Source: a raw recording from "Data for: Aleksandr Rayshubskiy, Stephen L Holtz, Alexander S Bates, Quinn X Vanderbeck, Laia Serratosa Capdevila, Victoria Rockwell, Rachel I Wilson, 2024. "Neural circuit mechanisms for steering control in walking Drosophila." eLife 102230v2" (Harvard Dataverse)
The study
The paper concerns neural circuits for steering in walking Drosophila. This part of the deposit holds 177 two-photon trials of the central complex from four experimental and four control flies.

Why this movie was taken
It is one of many control trials, not chosen for its content. From file labels (inferred), E-PG compass neurons express GCaMP6f, and the fly carries a transgene for the ATP-gated channel P2X2 but no P-EN1 driver; experimental flies have the driver, so that puffs can activate P-EN1 neurons. Top: green, inferred GCaMP6f; magenta, red detector, source unknown. Bottom: green dF/F of the same field, black-red-yellow-white, 0 to 1.0, relative to each pixel's 20th percentile. 250 frames, 0.2421 s each, 0 to 60.5 s. Inferred puffs (presumably ATP) at 7.8, 14.8, 22.2, 29.4, 37.4, 45.0 and 58.3 s. Each frame averages 3 volumes of 16 planes (nominal step 6 µm), so depths overlap. Smoothed, no motion correction; the recording is dim, so noise affects dF/F, and brain movement can too. Neuropil, orientation and scale are not given; walking is not shown.

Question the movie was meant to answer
Without the P-EN1 driver, does the green signal change over the trial, and is any change related to the puffs?

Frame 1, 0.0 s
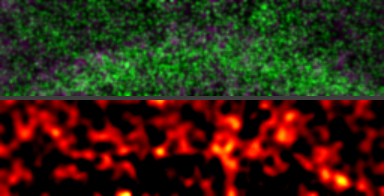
The E-PG neurons hold the fly's sense of heading. From other work, each has dendrites in one wedge of the ellipsoid body and sends output to the protocerebral bridge and gall (PMC5306390). Mutual excitation and broad inhibition keep one group active, a "bump" in the ellipsoid body that is repeated in each half of the bridge. P-EN1 neurons receive E-PG input in the bridge and project back to the ellipsoid body with an offset, so an imbalance between left and right P-EN1 cells moves the bump as the fly turns.

In experimental flies, ATP would open P2X2 cation channels and depolarise P-EN1. Here no driver should express the channel, so the puffs test for leaky expression, direct effects of ATP or pressure, and movement. In fly taste neurons, a P2X2 transgene without a driver gave no response to ATP (PMC7237442). The bump can also shift spontaneously, so one coincidence with a puff would prove little.

Before the first puff, the E-PG processes carry weak GCaMP6f signal along a broad, shallow arch. In other flies of this deposit, filmed in similar framing, the bump is one broad patch on one side of such an arch, with no copy in the other half. That suits the ellipsoid body seen obliquely and cut by the field edge better than the bridge, so a bump here should probably be single. The dF/F is instead scattered in small patches, inside and outside the arch, as noise would give.

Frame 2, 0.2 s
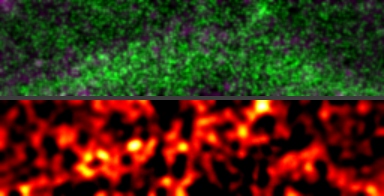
The E-PG population shows no recognisable change in its heading signal over this quarter second, which lies well before the first puff and so samples only the resting flicker. GCaMP6f rises by about 10% along the arch, but the tissue outside it brightens at least as much in proportion. A rise shared with unlabelled surroundings is not E-PG activity, and the first frame was probably just dimmer as imaging began.

Within that overall rise, the dF/F patches near the midline have mostly gone, and others appear along one flank. A bump that moved would probably leave some fading signal behind, because GCaMP6f usually takes a few hundred milliseconds to dim. Wholesale reshuffling between frames therefore favours noise.

The strongest dF/F now sits above the arch, where a faint GCaMP6f spot was already present. That continuity hints at a real labelled process or cell body, but brightening in one frame could be noise or slight brain movement.

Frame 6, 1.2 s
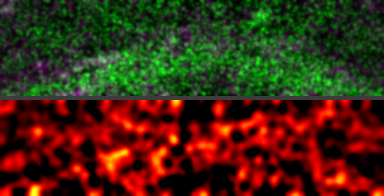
The E-PG population still shows no heading bump, and what looks most like one here is better explained by the brain settling. At 0.5 and 0.7 s, dF/F is high far out on one flank of the arch and at changing places beside the midline, and by 0.7 s on the far opposite flank too. The flank patch holds for about three frames while the midline patches last one, so they are not one structure brightening together.

The whole arch lies slightly toward its crest during this first second and then starts to sink back. Its outer margin therefore covers normally dim places, raising dF/F there, while the inner side toward the hollow loses signal. A bump would brighten one broad sector of E-PG processes through the thickness of the arch, not trace its margin on both sides. No puff has yet been given.

The spot above the arch keeps its faint GCaMP6f signal after its dF/F falls, which strengthens the case for a real labelled structure, though not for calcium activity in it.

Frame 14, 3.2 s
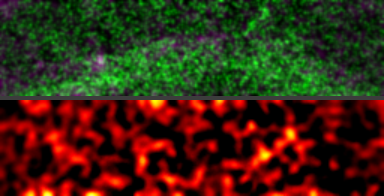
The E-PG population still shows no heading bump that can be followed, and the first puff is more than four seconds away. The most tempting sequence starts at 1.9 s, when high dF/F forms a streak along one flank of the arch, with a patch near the midline already present at 1.7 s. Patches then lie around the midline at 2.2 s and just beyond it at 2.4 s, and on the opposite flank at 3.2 s. A turning fly could shift its bump this way, but the patches do not join into one travelling peak. Most are back near baseline a quarter second later, and similar ones flare outside the arch.

Movement contributes early on. The tissue is still sinking from its starting position and settles by about 3 s, mainly along the axis from crest to hollow rather than sideways, so the outer margin keeps some false dF/F until then.

The labelled structure above the arch now looks like a compact bulb on a thin oblique process, a neurite that may carry a cell body or swelling. Its signal is high at 1.7 and 2.2 s but not at 3.2 s, so sustained calcium activity is unlikely.

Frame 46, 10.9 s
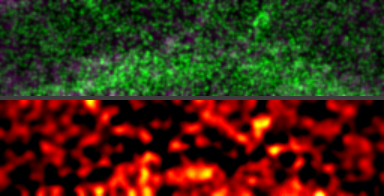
The E-PG population passes through the first puff, at 7.8 s, without a response that stands out from its flicker, as expected if no P-EN1 cell carries P2X2 here. GCaMP6f over the arch is about 2% higher in the two seconds after the puff than before it, within the range seen at puff-free moments. In a fly of this deposit with the P-EN1 driver, E-PG signal starts to climb within about half a second of a puff and peaks near one second, so a response of that size would be plain.

About half a second after the puff, at 8.3 s, dF/F patches line the lower arch near the midline, but by 9.7 s that stretch is mostly dark and the stronger patches lie out on both flanks. At 10.9 s the midline patch is back. Each of these fades within a frame, too fast for a bump pushed aside and restored. The tissue has also drifted slightly toward the hollow by 10.9 s, which would raise dF/F along the inner side of the arch, where this patch lies.

The neurite above the arch forms a compact hook at 10.9 s, but its brightness is only modestly above average, so the new shape needs no calcium rise. One puff cannot settle the question.

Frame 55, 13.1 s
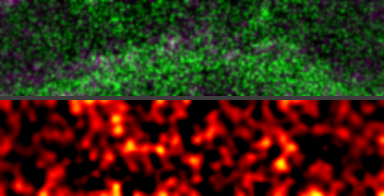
The E-PG population stays in its unstructured flicker between the first puff and the second, due at 14.8 s, so these frames mainly serve as a baseline for the next test. The midline dF/F streak of 10.9 s has broken up by 11.2 s. GCaMP6f would probably still be fading after a quarter second, so this argues against a displaced bump having been restored there. Later patches near the midline and on the flanks each last about a frame and do not connect. By 13.1 s some of the strongest lie above the arch, where little labelled neuropil is seen, again favouring noise.

The hook of the neurite relaxes into a faint streak. The red-detector spot on the opposite flank returns from 11.7 to 12.6 s, then weakens at 13.1 s as one near the arch's crest stands out. These dim spots flicker from frame to frame much as the rest of the field does, so their changes are a poor guide to depth. The arch itself drifts back toward its earlier position over the same seconds, a small movement without any matching E-PG signal.

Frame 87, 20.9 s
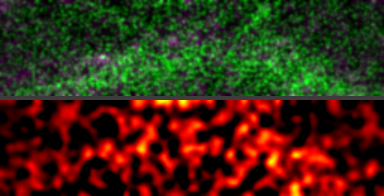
The E-PG population passes through the second puff, at 14.8 s, with no response that stands out, the second failure in a row and again what a fly without the P-EN1 driver should show. GCaMP6f over the arch averages about 2.5% higher in the following two seconds, at the upper edge of its puff-free fluctuation. At 15.8 s, one second after the puff, dF/F is no stronger or more ordered than at 14.3 s, and no sector of the arch stands out. With P2X2 in P-EN1, a large patch would be expected by then.

By 18.2 s dF/F looks somewhat denser along the lower arch, then gathers near the midline at 19.7 s and on one flank at 20.9 s, where raw GCaMP6f also brightens. A drifting bump is conceivable, but each patch is back near baseline in the next frame and the steps are unconnected. The timing is also late for a direct effect of ATP.

The neurite is a compact spot at 19.7 s and a long oblique streak at 20.9 s, without a lasting change in brightness. By then the arch has begun to creep back toward its crest, so slight movement is enough to explain it.

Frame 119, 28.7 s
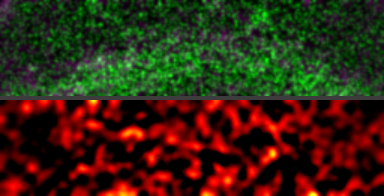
The E-PG population shows no clear response to the third puff, at 22.2 s, again as expected without P2X2 in P-EN1. One flank of the arch has raised dF/F at 22.1 s, essentially at puff onset, and again at 23.6 s, but not at 24.8 s. The first patch has largely faded a quarter second after it appears, so the flank was struck twice by brief fluctuations rather than held by a resting bump. A patch already present so close to onset also cannot be credited to ATP. The later patches do not connect, and by 28.7 s dF/F is sparse again.

The neurite gives strong dF/F at 22.1 s and again at 24.8 s, with matching raw GCaMP6f, but each time it is back to average in the next frame. A calcium rise in one cell would probably take longer to clear. The arch is displaced slightly toward its crest from about 21 to 24 s, which would carry the bright bulb onto its normally dim rim, so movement with noise explains the flash at 22.1 s at least as well as calcium.

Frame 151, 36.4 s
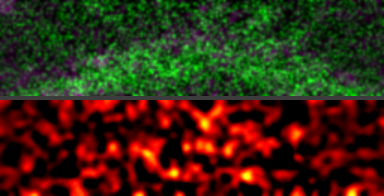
The E-PG population gives no clear response to the fourth puff, at 29.4 s. About half a second after the puff, dF/F lies low on the flanks and is weak near the midline, and GCaMP6f averaged over the arch barely changes. Any direct excitation by ATP would have had to be small or brief.

By 31.3 s, patches cluster just beside the midline in one half of the arch, with a weaker one far out on the opposite flank. All of them are back at baseline in the next frame, which does not suit GCaMP6f, and the arch as a whole is no brighter. In other flies of this deposit the bump is one broad sector that holds for seconds, so this scatter of brief patches is probably noise. Patches lie in the same medial region at 32.6 s in a different arrangement, and by 35.2 s dF/F is sparse again.

The neurite is brighter than average at 31.1 and 31.3 s, then fades. Two frames are long enough for a small calcium rise, but such pairs are common in so dim a signal. Nothing links it to the puff.

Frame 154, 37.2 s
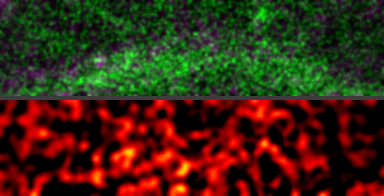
The E-PG population keeps flickering without a trackable heading bump up to 37.2 s, just before the fifth puff, due at 37.4 s, so this stretch is the baseline for that test. Most dF/F patches rearrange within a quarter second, which GCaMP6f would probably be too slow to do, so noise still dominates.

One flank patch does a little better. It lies at nearly the same place at 36.9 and 37.2 s, weak at first and stronger in the later frame, so a brief rise in local E-PG calcium is possible. With so many small patches, however, some will fall on the same place twice by chance, and this one is much smaller than the broad sector a bump fills in other flies. Because it precedes the puff, its mere presence afterwards would not show an ATP response.

The neurite is compact at 37.2 s and the red-detector spot is distinct. Both lie within their ordinary flicker, so they say little about calcium or depth.

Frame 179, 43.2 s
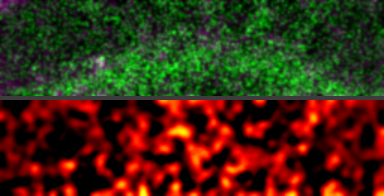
The E-PG population gives no clear response to the fifth puff, at 37.4 s, again consistent with no P2X2 in P-EN1 neurons. At 38.1 s, 0.7 s after onset, the earlier flank patch has gone and much of the lower arch near the midline has low dF/F, but similar gaps open without puffs.

A strong cluster appears at 40.3 s, just beside the midline in one half, nearly three seconds after onset and so late for direct excitation. Part of it is still fading a quarter second later, as GCaMP6f might, but it has gone by the next frame. A larger cluster flares at 43.0 s on the other side of the midline, with a compact patch on the opposite flank, while GCaMP6f over the whole arch is about 5% above average. All of it has collapsed by 43.2 s. A heading bump would not appear and vanish within half a second, nor would the rest of the arch brighten with it, so noise and a brief overall fluctuation explain this better.

The neurite is a little brighter at 41.3 s but not in the neighbouring frames, so no sustained calcium rise is seen in it.

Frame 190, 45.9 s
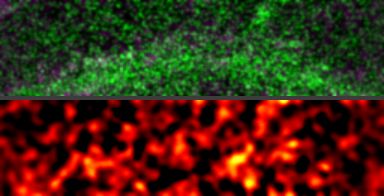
The E-PG population gives no prompt response to the sixth puff, at 45.0 s, although a cluster appears within a second of it. At 45.4 s dF/F is modest and scattered, much as just before the puff, whereas in a driver fly of this deposit the E-PG signal is usually already climbing within half a second of a puff.

At 45.9 s a compact cluster lies just beside the midline in one half of the arch, with a weaker patch on the opposite flank. In the ellipsoid body, a bump should be one broad sector, so the distant second patch is no support for it. Nearby parts of the same half were also high at 43.7 and 44.2 s, before the puff, with lulls between, so a return there can be spontaneous or noise. GCaMP6f averaged over the arch in the two seconds after the puff is no higher than before it. Persistence of the cluster in the next frames would favour calcium over noise, but would not by itself implicate ATP.

The neurite is compact and somewhat brighter at 45.9 s, within its ordinary flicker.

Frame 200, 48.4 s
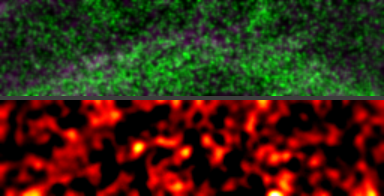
The E-PG population does not hold the cluster seen at 45.9 s. By 46.4 s it has split into small separate patches and the patch on the opposite flank has faded. One small piece stays weakly raised to 46.4 s, so a brief local calcium rise is not excluded, but a stable heading bump is.

The same half of the arch regains dF/F at 47.1 s and more broadly at 47.6 s, then breaks up by 47.9 s. These returns use different places within that half, and the half as a whole is barely brighter than the other, so noise is a sufficient explanation. In other flies of this deposit an active E-PG sector stays bright over its whole width for seconds. At 2.6 s after the sixth puff, the broader rise is also late for direct ATP excitation, so this interval adds no evidence of leaky P2X2.

The neurite is compact at 47.9 s while the red-detector spot is sharp, with no lasting change in the neurite that would report calcium.

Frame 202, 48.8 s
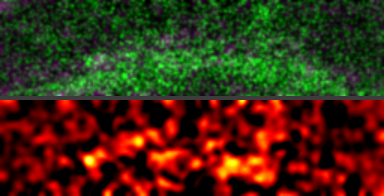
The E-PG population shows a broad dF/F rise just beside the midline by 48.8 s, one of the larger joined patches so far, but nothing yet shows that it is a heading bump. At 48.6 s only two small separate patches mark the same stretch, and within a quarter second they merge into one, with raw GCaMP6f also somewhat brighter on its outer side. GCaMP6f can rise that fast, so a burst of local E-PG calcium is possible.

However, dF/F also rises at several places along the other half of the arch, including beside the red-detector spot, instead of in one sector as a bump should. In the same frame the tissue appears shifted very slightly toward the crest of the arch. A small movement that brings labelled neuropil over normally dim places, added to noise, would suit this spread better. At 3.8 s after the sixth puff, direct ATP excitation is unlikely.

The neurite becomes compact without brightening, so it does not share the rise.

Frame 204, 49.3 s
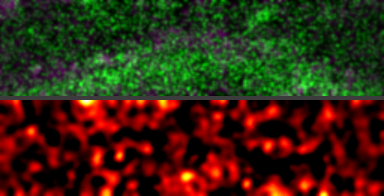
The E-PG population does not sustain the broad rise beside the midline, so that candidate fails as a stable heading bump. By 49.1 s much of the joined patch has given way to low dF/F, leaving only fragments around the gap. GCaMP6f would probably still be fading after a quarter second, so noise or movement explains most of the 48.8 s peak better than a calcium burst. One patch in the other half does persist at 49.1 s, but is lost by 49.3 s.

The arch is back at its usual position in these frames, so the broad rise came and went with the slight shift seen at 48.8 s. At 49.3 s the higher dF/F near the midline lies along the lower side of the arch, in new places, as noise would. The neurite lengthens into an oblique streak and the red-detector spot becomes diffuse, but changes this small are part of their usual flicker. No puff falls in this interval, so it offers no new test of P2X2.

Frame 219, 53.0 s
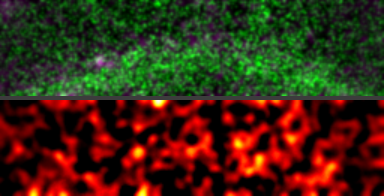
The E-PG population still shows no stable heading bump, although one half of the arch, part-way out from the midline, becomes active-looking several times. A dF/F patch sits there at 50.5 s, with brighter raw GCaMP6f, and a compact one lies slightly farther out at 51.0 s. Little remains by 51.8 s, then clusters return at 52.5 and 53.0 s with different internal arrangements. The peaks are not in one place, and the strongest at 50.5, 51.0 and 52.5 s are each back at baseline in the next frame.

Weak, spontaneous E-PG activity deserves some weight, because a real bump can fade and return to the same sector, as in a resting fly (PMC5306390). That return would last longer and fill the sector, however, and the two halves of the arch brighten equally on average over these seconds. Repeated noise in a dim recording is therefore the simpler reading.

The tissue barely moves here, so movement is not needed to explain the clusters. No puff falls here, so these returns show how much the signal fluctuates without ATP before the final test at 58.3 s.

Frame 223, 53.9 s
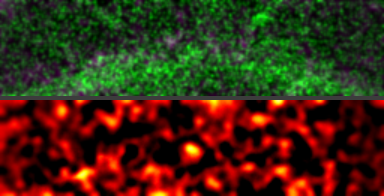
The E-PG population drops the cluster it showed part-way out in one half: by 53.2 s it has become a dimmer spread. This again rules out a stable bump there. Near the midline a compact dF/F peak appears at 53.5 s at the arch's upper margin and is weaker at 53.7 s. Another stands out at 53.9 s, when raw GCaMP6f also brightens, but it lies deeper in the arch, at a place that was near baseline a frame earlier. The two are therefore separate flickers and not one site rising twice. Each is small compared with the arch's thickness, and a patch low on one flank that accompanies the second stands out only at 53.9 s.

The tissue holds its position through these frames, so movement within the plane is not the cause. The red-detector spot fades after 53.0 s and by 53.9 s another stands out near the crest, but such dim spots flicker independently and do not establish a change in depth. No puff falls here, so this remains baseline.

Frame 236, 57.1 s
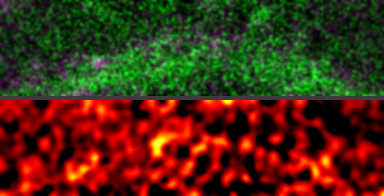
The E-PG population again fails to hold a bump: the midline dF/F peak of 53.9 s is gone by 54.4 s, and activity stays weak and scattered through 54.9 s. A brief calcium rise there remains possible, but not a sustained heading signal.

By 57.1 s a larger patch joins up beside the midline, in the half that carries the red-detector spot, and dF/F is also raised on both flanks. A bump in the ellipsoid body should occupy one sector, so three separated sites do not suit it. GCaMP6f over the whole arch is about 5% above average in this frame and not in the ones beside it, so part of the rise is general. The strongest central patches at 55.4, 56.6 and 57.1 s also switch sides of the midline and lie near the arch's upper margin. There, the low resting signal lets noise or a slight tissue shift produce high dF/F.

Because these patches precede the 58.3 s puff, their presence afterwards would not indicate an ATP response.

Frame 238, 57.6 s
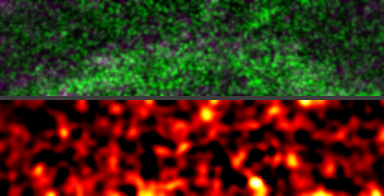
The E-PG population loses the joined patch beside the midline within a quarter second, faster than GCaMP6f would probably dim, so that patch was most likely noise or tissue movement, not a bump. By 57.3 s its place at the arch's upper margin is mostly low, and both flank patches have faded too.

In the half without the red-detector spot, a compact dF/F patch appears low in the arch at 57.3 s. A stronger one lies slightly farther out and lower at 57.6 s, with some brighter raw GCaMP6f. A brief local calcium rise that shifts outward is possible, but the first patch has gone when the second appears, and two neighbouring patches cannot establish a path. A compact peak above the arch at 57.6 s, where little labelled neuropil lies, shows that noise can look similar.

The neurite weakens and then returns as an oblique streak, while the arch keeps its position. The final puff is still 0.7 s away, making the new patch part of its baseline.

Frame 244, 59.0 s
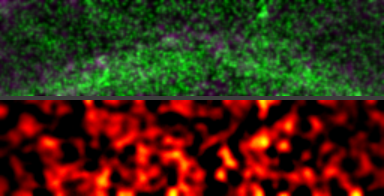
The E-PG population gives no clear, broad response in the first 0.7 s after the seventh and last puff, at 58.3 s, again what a fly without P2X2 in P-EN1 neurons should show. In a driver fly of this deposit, a large E-PG patch is obvious by this delay. The low patch of 57.6 s is gone by 57.8 s, too fast for GCaMP6f decay, so it was probably noise.

At 58.6 s dF/F remains modest and scattered. By 58.8 s a strong patch lies far out on one flank, with another part-way out in the other half. The flank patch is lost by 59.0 s. The other seems to stay, but its later peak lies closer to the arch's upper margin, where the resting signal is low and noise or slight movement can mimic activity. Neither fills a broad sector as a bump should, and GCaMP6f averaged over the arch does not rise.

The neurite narrows to a compact shape by 59.0 s without becoming brighter overall, so it gives no sign of a late ATP effect.

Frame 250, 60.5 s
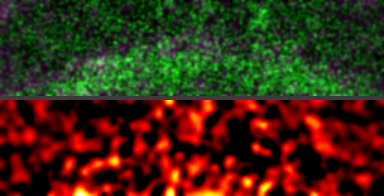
The E-PG population ends the trial, 2.2 s after the seventh puff, without a delayed response or a stable heading bump. The part-way patch of 59.0 s is gone by 59.3 s, so it was probably noise or movement. The best later candidate, at 59.8 s, is compact, with brighter raw GCaMP6f beside the red-detector spot. About half of it remains a quarter second later, as a brief calcium rise might, but it then disappears. By 60.5 s strong dF/F lies along the lowest imaged part of the arch, where noise at the field edge could inflate it.

The neurite does not hold a raised signal from 60.0 to 60.5 s. Its bulb stays near average brightness, and its shaft brightens in one frame only, so sustained calcium is unlikely.

Averaged over all seven puffs, GCaMP6f along the arch rises by only about 0.6% in the two seconds after a puff, within the roughly 1% either way expected by chance, and no single sector responds. That fits absent P2X2 in P-EN1, although the dim recording could hide small effects.

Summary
E-PG neurons hold the fly's heading as a bump of activity in the ellipsoid body, copied into each half of the protocerebral bridge. In other work, P-EN1 neurons shift that bump as the fly turns. Here the E-PG processes kept the same broad, dim arch from 0 to 60.5 s, more likely the ellipsoid body seen obliquely than the bridge, because in three other flies of this deposit with similar framing the bump is one-sided and unpaired. No bump could be followed. The strongest dF/F patch in each frame was, on average, back at baseline in the next, much faster than in those flies, where bumps lasted seconds. Repeats at one place were about as common as when the frames were shuffled, so the flicker is mostly noise. The tissue also settled by 2-3 pixels over the first 3 s, which explains the false rises at 0.5-0.7 s along the arch's margin, and drifted slightly up to about 25 s. Averaged over 1 s, no sixth of the arch rose by more than about 8%, whereas bumps in the other flies reached 100% or more. A moving bump of usual size was therefore absent from the imaged arch, not merely hidden.

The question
Largely answered for effects of ordinary size. The green signal fluctuates, but no repeatable change follows the puffs. From two seconds before to two seconds after, the arch changed by +1.8, +2.5, +1.3, +0.3, -0.4, -0.3 and -1.3%. The mean, +0.6%, lies within chance (about -1 to +1%), and no sector responded. In one fly with the P-EN1 driver, every puff raised E-PG signal strongly, starting within about half a second. The tempting cluster at 45.9 s had mostly gone by 46.4 s and resembled others without puffs (43.0, 48.8, 57.1 s). This fits absent P2X2 in P-EN1 and argues against a large direct effect of ATP or pressure. It cannot exclude effects of a few percent, nor a bump shift, because there was no bump to shift. It also cannot show that ATP reached the tissue.

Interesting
1. Why no bump? The E-PG population may have been quiet: bumps can fade while a fly stands still for long (PMC5306390), and another control fly showed none for over 30 s before one appeared. A bump could also lie in the part of the ring outside the field, or stay fixed and be lost in the dF/F baseline, though no sector stood out in raw GCaMP6f. Confidence is low. Walking data and a field covering the whole ring would test this.

2. The neurite above the arch is a compact bulb on an oblique process, perhaps an E-PG cell body or swelling. Its flashes (1.7, 2.2, 5.1, 22.1, 24.8 s) mostly lasted one frame and did not vary with the red-detector spot. I am fairly confident that noise and slight movement dominate. Plane-by-plane imaging and tracing would test this.

3. The apparent preference for one half at 43.7-53.0 s did not hold up: both halves were about 0.6% above their averages, so a preferred heading need not be invoked. Brighter imaging of the same fly would show whether any weak activity exists there.

